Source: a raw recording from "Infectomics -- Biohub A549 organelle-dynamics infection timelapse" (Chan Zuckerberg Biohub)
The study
Live A549 human lung adenocarcinoma cells carrying fluorescent reporters were filmed over time on Mantis, a combined label-free and light-sheet microscope, under three conditions: uninfected (well B2), dengue virus at MOI 5 (B3) and Zika virus at MOI 5 (B4), with 81 fields each.

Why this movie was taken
It is one of many fields collected to record cell and organelle dynamics during infection; it was not chosen for what it shows and may be uneventful. Left panel: fluorescence, green = CAAX-mScarlet (plasma membrane), magenta = H2B-IFP (nucleus). Right panel: label-free phase of the same field, one plane. No channel reports which cells are infected. There are 11 frames, 120 min apart, from 5 h to 25 h after infection (taking the archive's 'hours post perturbation' as the first frame); 0.260 µm per pixel. Fluorescence is a projection that may not span the cells' whole depth, shown at gamma 0.7 with fixed contrast; the brightest parts can saturate. Bleaching, drift and focus are uncorrected. Fields of one well can overlap, so they are not independent replicates.

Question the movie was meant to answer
Do the shape, membrane, nuclei, number or behaviour of cells in a Zika-exposed well change between 5 and 25 h, and if so how and when?

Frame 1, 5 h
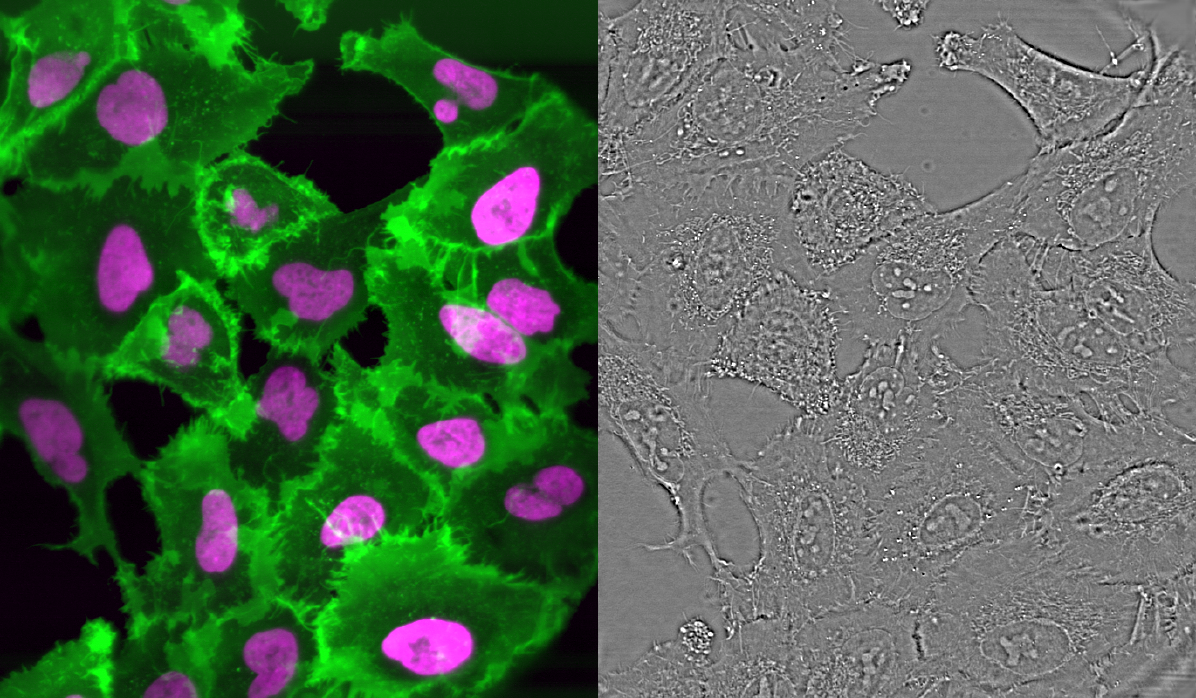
These A549 cells form a loose epithelial sheet: each spreads flat on the substrate, extends filopodia and thin lamellae, and overlaps its neighbours, leaving a few bare gaps. CAAX-mScarlet, anchored by its lipid tail, reports the plasma membrane and is strongest where edges ruffle, fold or overlap; H2B-IFP reports chromatin. Phase adds nucleoli and the granules and vesicles around the nucleus.

Zika virus is known to enter by endocytosis, translate its RNA genome at the ER and rebuild ER membrane into replication compartments. At MOI 5 most cells would be expected to receive virus, but nothing here identifies the infected ones. At 5 h infection is probably in early translation and replication, before most virus release, so gross damage is not expected yet.

The sheet indeed looks largely healthy: about twenty interphase nuclei, well-defined nucleoli, spiky adherent margins and no obvious mitosis. Several nuclei are lobed, and one cell near the upper gap has a small separate chromatin body, probably a micronucleus; such irregularity is common in this aneuploid line. Two compact cells left of centre differ, with membrane-rich borders, dim, uneven chromatin and densely granular cytoplasm. They may be stressed or less spread, and infection cannot be assumed. Variable reporter brightness probably reflects expression and cell thickness.

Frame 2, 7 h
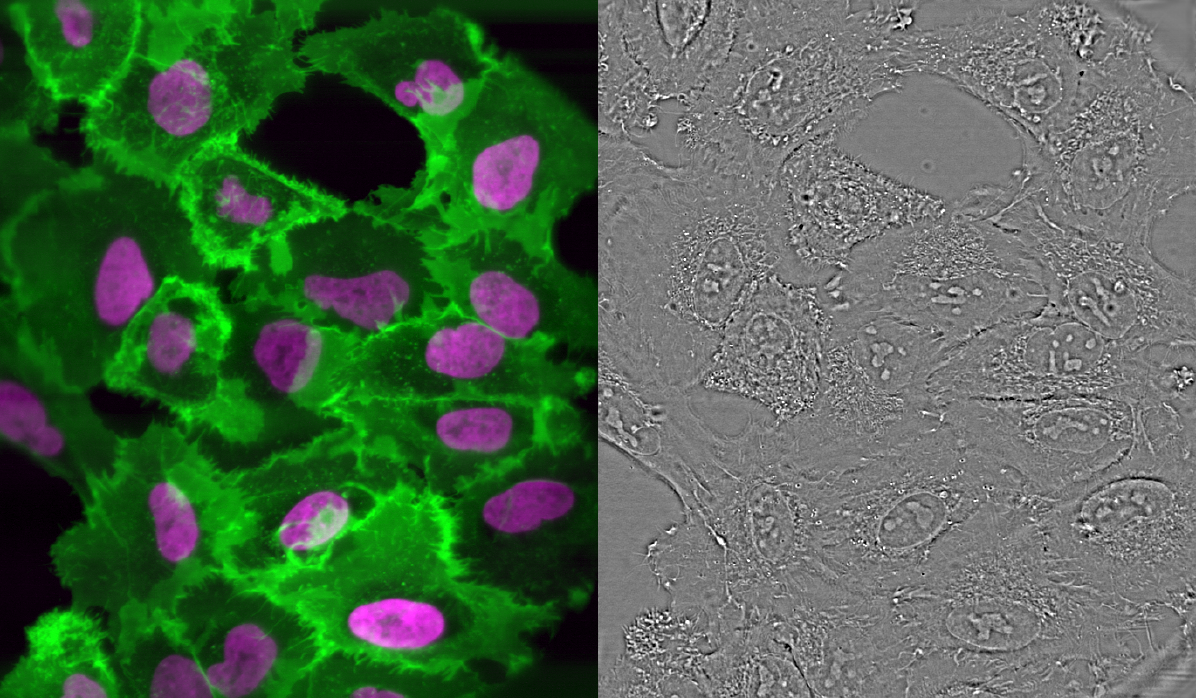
The sheet is closing up as its cells migrate and spread. Cells in the centre have pushed broad lamellae into the small bare spaces, filling most of them, and cells above the upper gap have met, so it is now enclosed. This probably reflects actin-driven protrusion into free space, with neighbours sliding over or under one another: a straight-edged, CAAX-rich lamella now crosses part of a central nucleus.

Nuclei deform as the cells move. One central nucleus is drawn out sideways, while the bilobed nucleus near the right edge has become a smoother ellipse, which suggests that some of the lobing is mechanical and reversible. The presumed micronucleus now lies against its main nucleus, so it may instead be a connected lobe.

The two compact cells remain attached, and the lower one shows clear nucleoli, arguing against rapid death. No mitosis or death is visible. H2B is dimmer in almost every nucleus, by about a fifth at the median, and uninfected fields dim as much between 5 and 7 h, so this is probably bleaching or another imaging effect, not chromatin loss. This motility looks ordinary and cannot be attributed to Zika.

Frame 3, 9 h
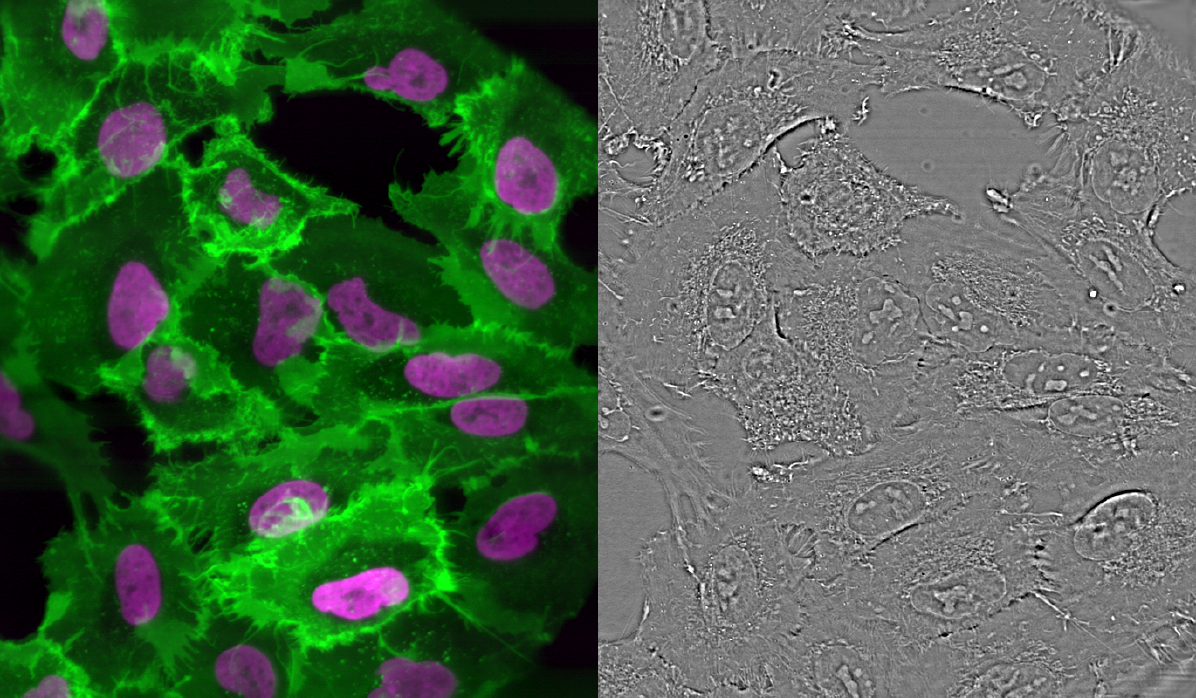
The sheet is rearranging rather than steadily closing, so the trend I described at 7 h was too simple. Neighbouring nuclei move in different directions, which stage drift cannot explain. The upper gap changes shape but stays open, and the space beside the lower compact cell has widened as that cell shifts.

That cell has become more spread and polarised: its nucleus lies toward one end, while granular cytoplasm and a ruffled, CAAX-rich margin extend away from it. This suggests active migration and weakens the idea that it is dying. The upper compact cell stays attached, with dim, irregular chromatin.

Nuclei keep deforming: the one drawn out sideways is now bent, and the brightest has become indented, probably under cytoskeletal tension or crowding. Near the upper gap, the presumed micronucleus now looks continuous with its nucleus, supporting a connected lobe. No mitosis, rounding or detachment is evident, so nothing here points specifically to Zika.

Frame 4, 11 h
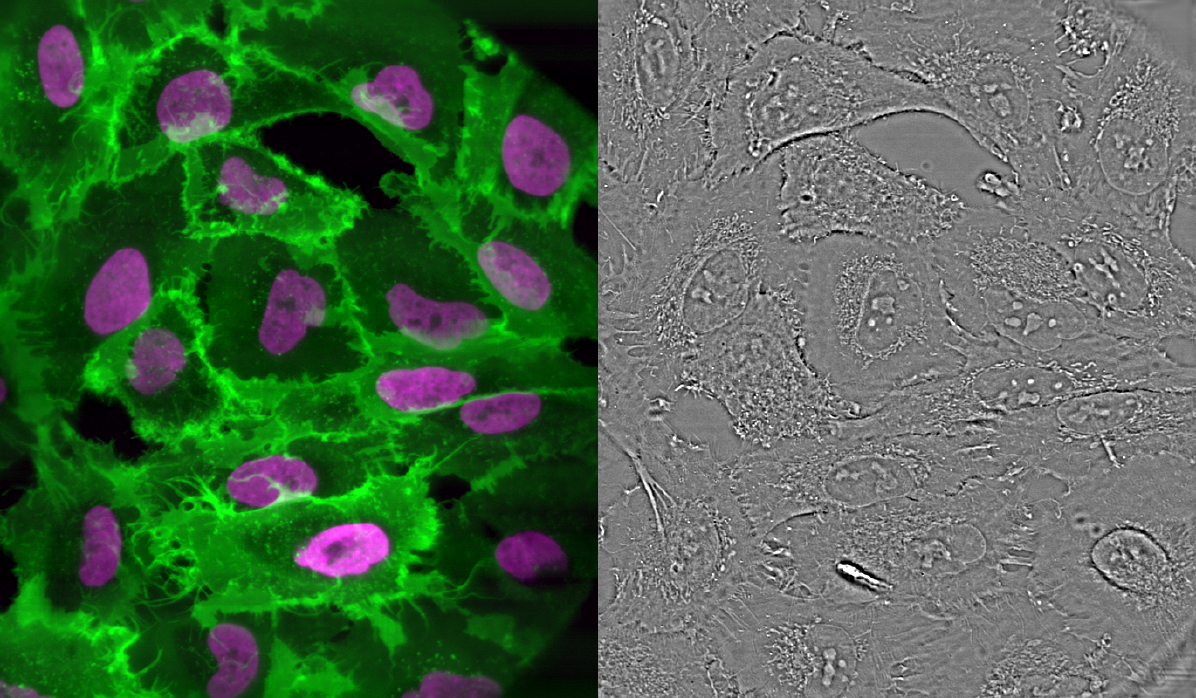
The sheet is closing again: cells around both main gaps have advanced, and each gap is much smaller than at 9 h. Beside the lower compact cell, neighbours spread over bare substrate with broad lamellae. Above the upper compact cell, the margin is a smooth concave arc between attached ends, as expected of an edge under tension, probably from a contractile actin bundle, though actin is not labelled.

Protrusion is balanced by withdrawal. The cell with the brightest H2B now has long, branching CAAX-positive strands on its left side, probably retraction fibres left anchored as its edge pulled back.

That cell's indented nucleus has smoothed to an ellipse, while one at lower left has become concave, so deformation remains reversible. The lower compact cell stays spread, with a rounder nucleus. Near the lower right, a formerly lobed nucleus is more compact and has a strong phase rim; early rounding or crowding could explain this, but its H2B shows no mitotic condensation. Nothing is specific to Zika.

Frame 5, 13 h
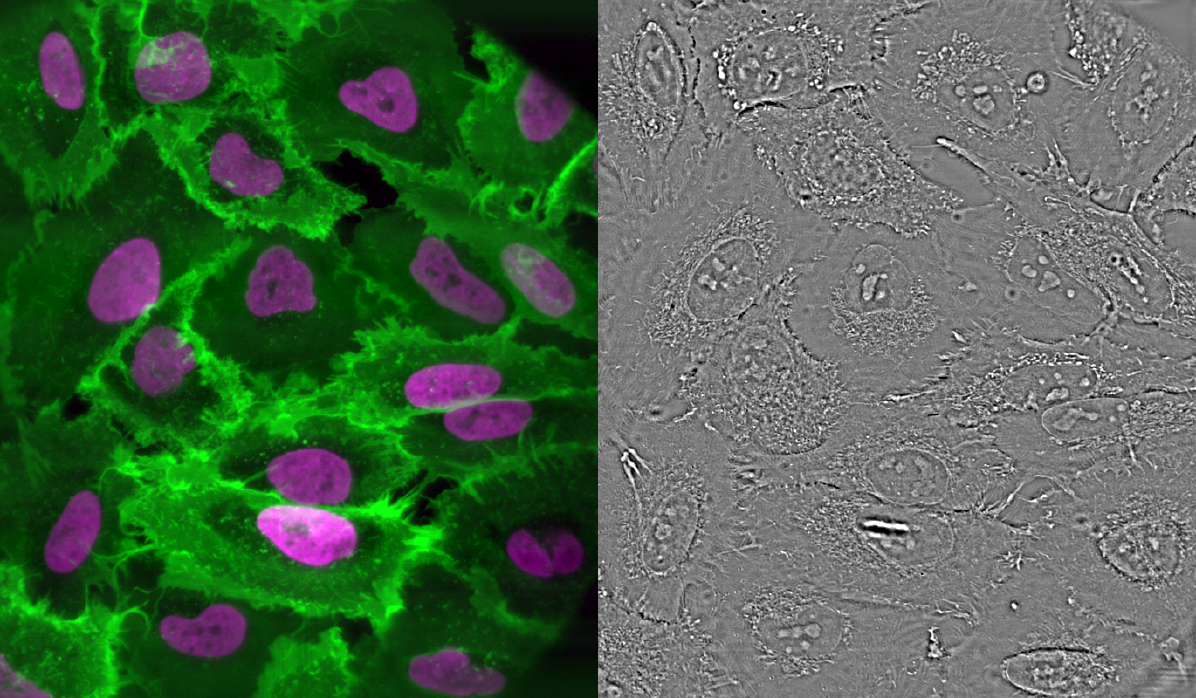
The cells have nearly sealed the sheet. The cell above the upper gap has lost its taut arc and spread inward, leaving only a small opening, and the space beside the lower compact cell is now a slit. Neighbours near the brightest nucleus still pull apart, with CAAX-rich strands spanning a small gap, probably retraction fibres.

The central cell has polarised internally: granules that ringed its nucleus at 11 h now gather below it, against a newly flattened, slightly concave side of a trilobed nucleus. Centrosome and Golgi repositioning could do this during ordinary migration. In other work, Zika replication compartments also cluster beside the nucleus and indent it, so this cell is worth following, but one unlabelled cell cannot decide.

Elsewhere the bent nucleus has straightened, and the upper compact cell shows clearer nucleoli, weakening the idea of stress. The lower-right nucleus has lost its strong rim and is cleft again without condensing, so the early rounding I suggested did not develop. No mitosis or death is visible.

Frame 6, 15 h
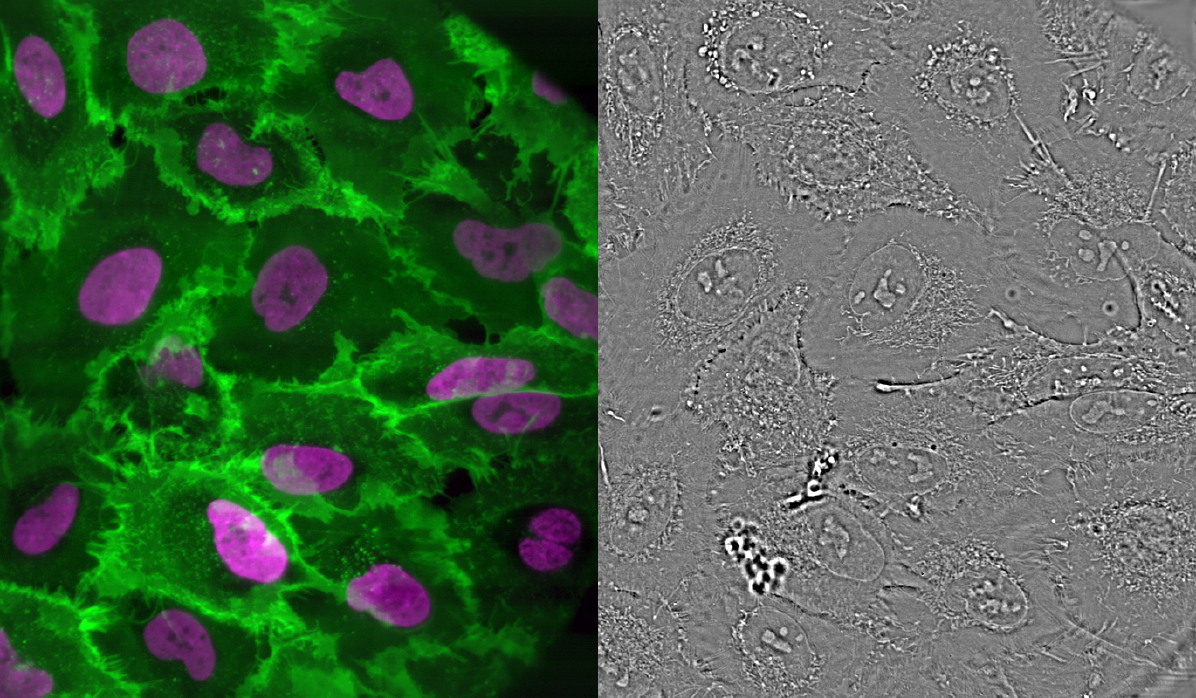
One cell is entering mitosis. At the lower right, the cleft nucleus has become more compact, its nucleoli have disappeared in phase, and its H2B has resolved into coarse, thread-like condensed chromatin, the most strongly textured nucleus in the field. This is the appearance of late G2 or prophase, before the cell rounds.

The central cell has reorganised in a way that weakens the replication-compartment idea: its nucleus has regained a mostly smooth oval outline with only a small notch, and its granules have shifted to the right and lower right. Polarity change during migration fits better than a fixed perinuclear mass.

The sheet keeps remodelling. The upper gap has sealed but for pinholes, while small openings appear to its right and between the central cells, where neighbours pull apart. CAAX-rich lamellae with sharp edges now cover parts of several nuclei, including the lower compact cell's, whose visible H2B area has shrunk.

Highly refractile clusters have appeared beside the brightest nucleus. They contain no evident H2B, and the field's nuclei can still be accounted for, so they may be remnants of a cell that died elsewhere; local blebs or vacuoles remain possible. No death in place is evident, and nothing points specifically to Zika.

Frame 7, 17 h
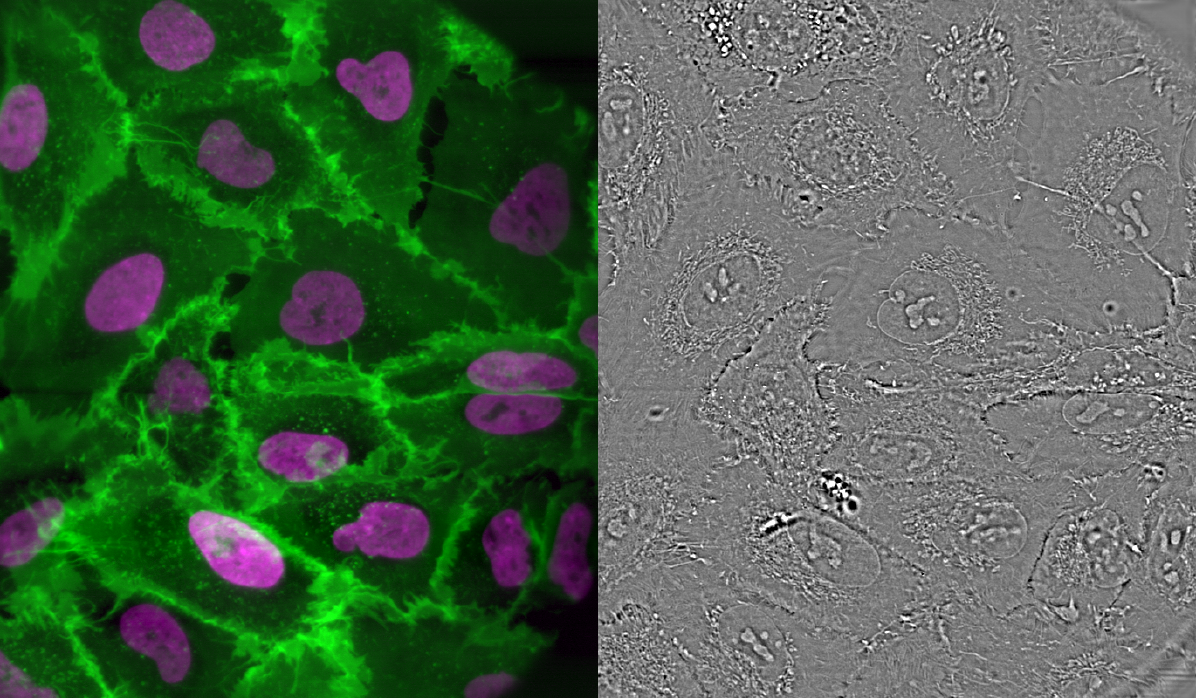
The condensing lower-right cell has now very probably divided. Its compact, thread-textured nucleus has been replaced by two elongated nuclei on either side of where it lay, with smoother chromatin and re-formed nucleoli. The left one has a scalloped outline and sits in a compact cell with a sharp phase border, as expected of a daughter respreading. The two-hour gap hid metaphase and anaphase. At least one cell in this Zika-exposed well therefore still cycles, whatever its infection status.

The central cell's nucleus has rounded, with granules now along its right and upper sides, further weakening a fixed replication compartment. The lamella has withdrawn from the lower compact cell's nucleus, so its earlier small H2B area was overlap, not shrinkage. At upper right the opening between neighbours is now a long slit crossed by CAAX-rich strands.

The cell at the top edge has been accumulating coarse, refractile vesicles around its nucleus, and they are now conspicuous. Lipid droplets, lysosomes or vacuoles could look like this; uninfected cells can also be this granular, so it is not a sign of infection by itself.

Most of the loose refractile material lower down has gone and the cell beneath looks intact, which favours debris over that cell's blebs or vacuoles.

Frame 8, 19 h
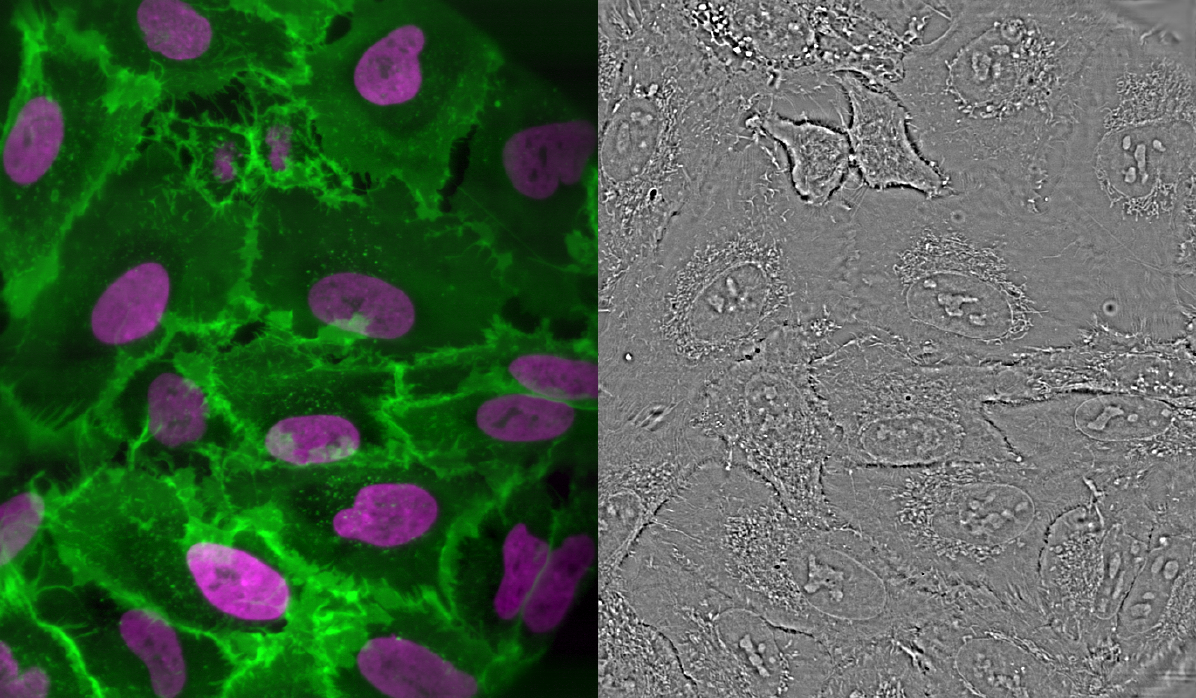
The upper compact cell has divided and is in telophase or very early G1. Its single bent nucleus at 17 h has been replaced by two small, plate-like H2B bodies, each in its own angular, sharply bordered cell, and the pair are pressed together along a narrow contact. The branching CAAX-rich strands around them look like retraction fibres left across the mother's footprint when it rounded for mitosis, which the two-hour gap hid. Such fibres normally keep daughters anchored and guide respreading. Together the two bodies show only about two fifths of the mother's H2B signal; because condensed chromatin should not lose histone, part of it probably lies outside the projected depth.

A tiny separate H2B speck sits beside the left plate, on the side facing its sister. It is probably a lagging chromosome or fragment left behind in anaphase, a common error in aneuploid cancer lines and a usual source of micronuclei.

This argues against my early idea that this cell was stressed. With the lower-right pair, whose nuclei still lie side by side, it shows that some cells in this Zika-exposed well still cycle, though their infection status is unknown.

Elsewhere, the central nucleus has stretched into an ellipse with granules around much of it, and no persistent indentation.

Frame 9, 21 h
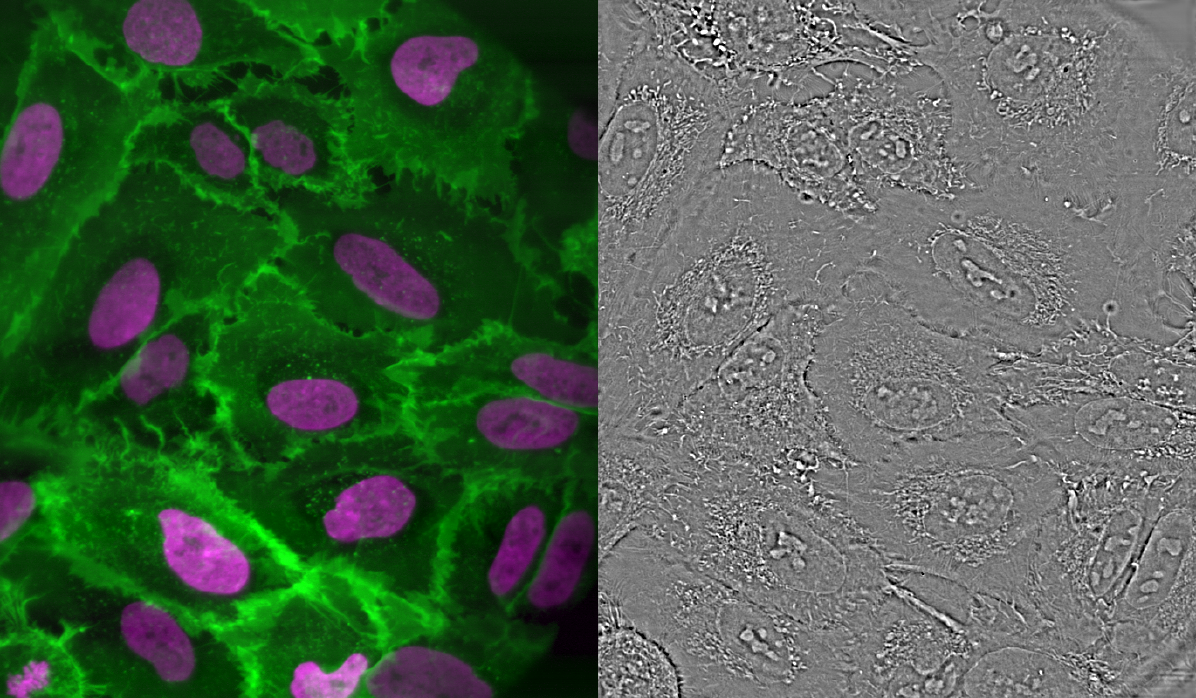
The upper pair are now clearly two daughters in early interphase. Their nuclei have grown from small, dim plates into smooth ovals with clear nucleoli, and their summed H2B is back to about the mother's level, so the earlier dimness was mostly depth. Their cytoplasm has spread into granular sheets and most of the strands around them have gone. A small H2B dot still lies beside the left nucleus, probably the speck seen at telophase now forming a micronucleus. The lower-right pair has also smoothed into two parallel ellipses, strengthening that division.

A third cell, at the lower-left corner, is in mitosis: it has rounded into a granular disc fringed by CAAX-positive fibres, and its bright, compact H2B has finger-like projections, which are condensed chromosome arms, as in prometaphase or a tilted metaphase. Apoptotic chromatin would instead form smooth, rounded beads, and no blebs are visible. A bright, lobed nucleus newly visible at the bottom edge is too cropped to stage.

Elsewhere, lamellae have withdrawn from several nuclei and the central nucleus has elongated and turned, as before. Cycling evidently continues at 21 h, without showing whether these cells are infected.

